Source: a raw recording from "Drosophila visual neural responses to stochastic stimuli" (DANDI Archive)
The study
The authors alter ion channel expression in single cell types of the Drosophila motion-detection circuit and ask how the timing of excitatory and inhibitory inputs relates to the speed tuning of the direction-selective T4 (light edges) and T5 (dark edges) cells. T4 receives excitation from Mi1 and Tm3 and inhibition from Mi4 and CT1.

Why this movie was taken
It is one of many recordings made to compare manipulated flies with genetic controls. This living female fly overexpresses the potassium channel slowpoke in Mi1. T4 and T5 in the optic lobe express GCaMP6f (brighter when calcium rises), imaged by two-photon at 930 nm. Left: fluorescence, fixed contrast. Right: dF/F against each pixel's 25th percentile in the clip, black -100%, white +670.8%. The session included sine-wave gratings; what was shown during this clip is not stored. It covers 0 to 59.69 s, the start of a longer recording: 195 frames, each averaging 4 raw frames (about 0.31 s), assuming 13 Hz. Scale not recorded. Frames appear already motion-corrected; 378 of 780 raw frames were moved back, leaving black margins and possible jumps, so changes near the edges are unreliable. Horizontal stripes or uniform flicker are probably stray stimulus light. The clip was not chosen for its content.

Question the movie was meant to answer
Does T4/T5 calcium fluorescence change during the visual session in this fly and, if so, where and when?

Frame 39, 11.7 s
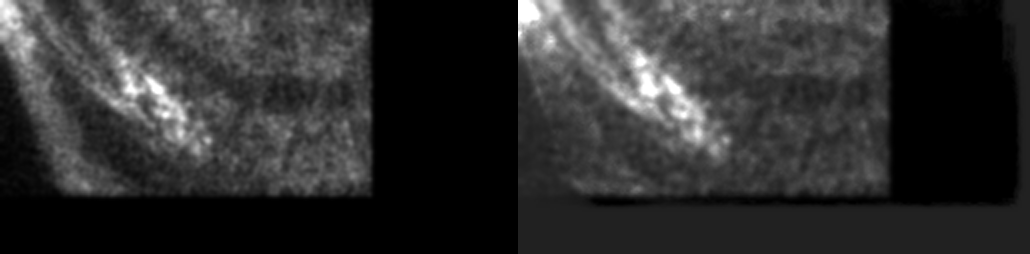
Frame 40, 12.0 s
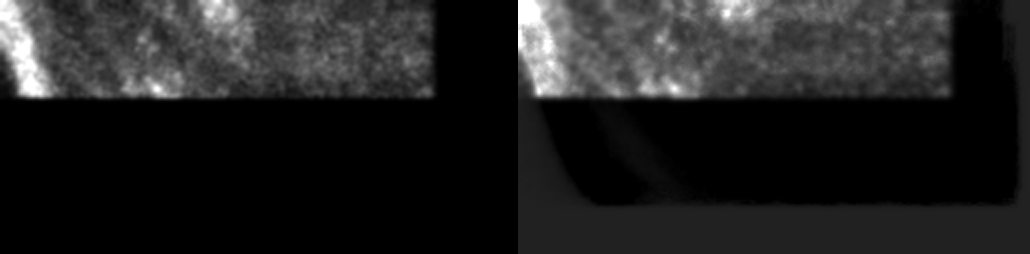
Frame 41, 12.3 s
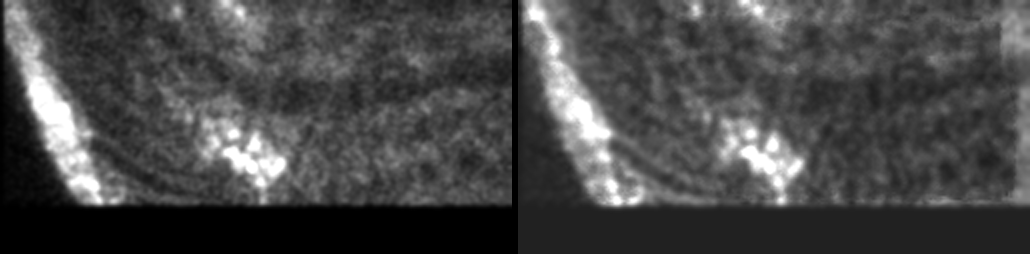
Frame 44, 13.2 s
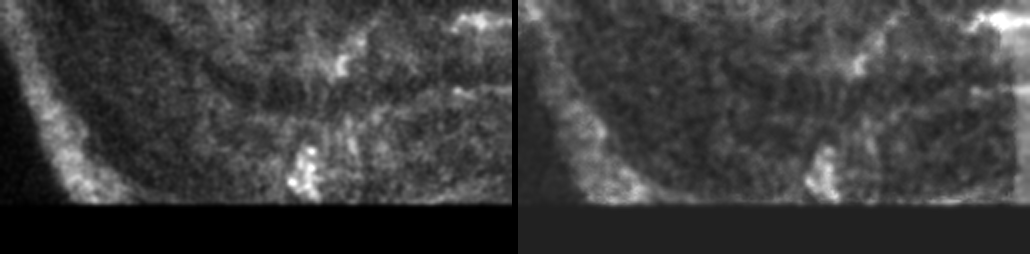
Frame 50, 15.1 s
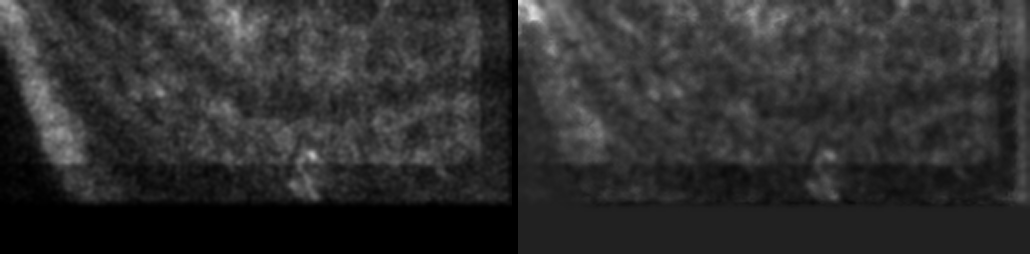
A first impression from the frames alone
Opposite sweep directions occupy different depths of the same T4/T5 territory. Seen: the sweeps leaving the band (11.4-13.5 s, 23.7-25.5 s) travel mainly through the deep part of the territory, ending in a compact cluster near the lower margin. Those returning to the band (34.2-35.1 s, 46.5-47.7 s) hug the gap border. Established: lobula plate layers with opposite preferred directions lie next to each other. Inference: the territory holds two such layers, so stimulus direction can be read from depth in one plane even with slowpoke overexpressed in Mi1. The first sweep also lit part of the gap border, so the separation is incomplete. That could be refocusing, imperfect selectivity or orthogonal-layer cells.

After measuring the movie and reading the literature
Opposite motion directions light separate neighbouring brain layers
In five of six fly recordings, activity sweeping one way across motion-sensing nerve endings runs along one layer and activity sweeping the other way runs along a parallel neighbouring layer, which matches the known layout of this brain region; the sixth recording was too weak to judge.

What could not be tested comes first. The stimulus is not stored, and every clip is the first minute of the same sequence with both outgoing sweeps before both returning ones. Direction and time therefore cannot be separated by these files, and stimulus direction, edge polarity and layer numbers are inferences.

What is seen is clear. In this fly, activity sweeps along the territory below the dark gap four times. In two of two outgoing sweeps it runs about 28-36 units from the gap, and in two of two returning sweeps about 11-19 units (one unit is two displayed pixels). A second registration with a wider search kept the two groups of frames apart without overlap.

Five other movies were opened. Using one rule and the same windows for all, activity maps of same-direction sweeps resembled each other more than any opposite pair in five of the five flies with usable sweeps: three with slowpoke in Mi1 and two genetic controls. The sixth recording, a control, had no detectable sweep. Focus drift is the most serious rival, because structure before the early and late sweeps matches poorly in the two most mobile flies. It matches well in three others, including both usable controls, and these show the same split.

Some measurements speak for caution. In this movie, a simple column test over the whole field found outgoing activity lower in only 10 of 19 columns. The last sweep has a second peak on the gap line, the first sweep lights part of the gap border, and the territory above the gap responds in both directions. A hand-placed axis failed in one manipulated fly. The separation is therefore real but not complete.

The marginal band adds an independent clue. It lights in the first sweep of each direction pair and not clearly in the second, in three of three flies measured. If each direction was shown with a light and a dark edge, this is what dendrites of only T4 or only T5 would do, while their terminals share a layer according to direction. That reading is inferred.

The simplest account is the known one. T4 and T5 terminals with opposite preferred directions occupy adjacent lobula plate layers, most likely layers 1 and 2 (rule stated in PMC5582866). PMC5047565 imaged direction-specific sublayers in the same terminals. Only the visibility of this layout in three Mi1>slo flies is left as new, and that is expected. The source paper could not be opened. The original remark that the sweep ends in a compact cluster is not supported, since the layer leaves the cropped field there.

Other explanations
(a) Focus or slow drift between early and late sweeps, 5%. For: order is confounded with direction; pre-sweep structure correlations between outgoing and returning periods are only 0.54-0.81 in the main movie and 0.16-0.47 in rec_15982456. Against: they are 0.74-0.95 in control rec_15982687, 0.79-0.82 in rec_15982344 and 0.84-0.96 in rec_15983037, where the split is still seen; a drift would need the same sign in five flies. 
(b) Registration or cropping, 1%. Against: depth survives a wider search, is visible against the gap in most single frames, and repeats in movies with few or no shifts. 
(c) Depth set by contrast polarity instead of direction, 1%. Against: band response differs within each pair, depth does not, in 3 of 3 flies; polarity itself is inferred. 
(d) A slowpoke effect, under 1%. Against: 2 of 2 usable controls show it.

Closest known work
Nearest opened: PMC5047565. Same: two-photon GCaMP imaging of T4/T5 terminals, with gratings in four cardinal directions activating specific lobula plate sublayers. Differs: gratings rather than a travelling sweep, no channel manipulation. Left as new: nothing in principle; only that the layout is visible in three Mi1>slo flies. 
PMC5582866 (opened): states the layer rule, citing Maisak et al. 2013 (not opened): layer 1 most frontal, front-to-back; layer 2 back-to-front; T4 light, T5 dark. 
PMC13211874 (opened): recordings start with light and dark edges in four directions to pick ROIs, assigned to layers A-D by location; different laboratory and manipulation. 
PMC5737883 (opened): T4 and T5 dendrites imaged separately in medulla and lobula; relevant to the band. 
PMC6797552: seen in search only, not opened.

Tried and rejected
Registration artefact: wider search, same result. Hand-picked regions: the a check axes, x-ranges and cut-offs were set after seeing the maps, so an axis-free test with one rule was added. For rec_15982456 the a check axis gave no separation; a per-column map with re-chosen windows and baseline then did (post hoc, with two contrary columns at x=170 and 190 in the last sweep), and the common-rule test agreed (15 of 16 columns). rec_15982379 gave nothing usable. Weak points kept in view: opposite-direction profile correlations in control rec_15982687 on the hand axis were not all negative (0.14, 0.20, -0.22, -0.17; the upper spots contribute), and the two returning profiles in rec_15983037 matched only at 0.45. 
Could averaging, projection or excerpting make it? Four-frame averaging blurs motion in time and cannot choose a depth by direction; the time-maximum maps agree with single frames; the excerpt fixes the order, which is why direction and time stay confounded. Multi-spot events near frames 32-37 and 72-77 were not analysed.

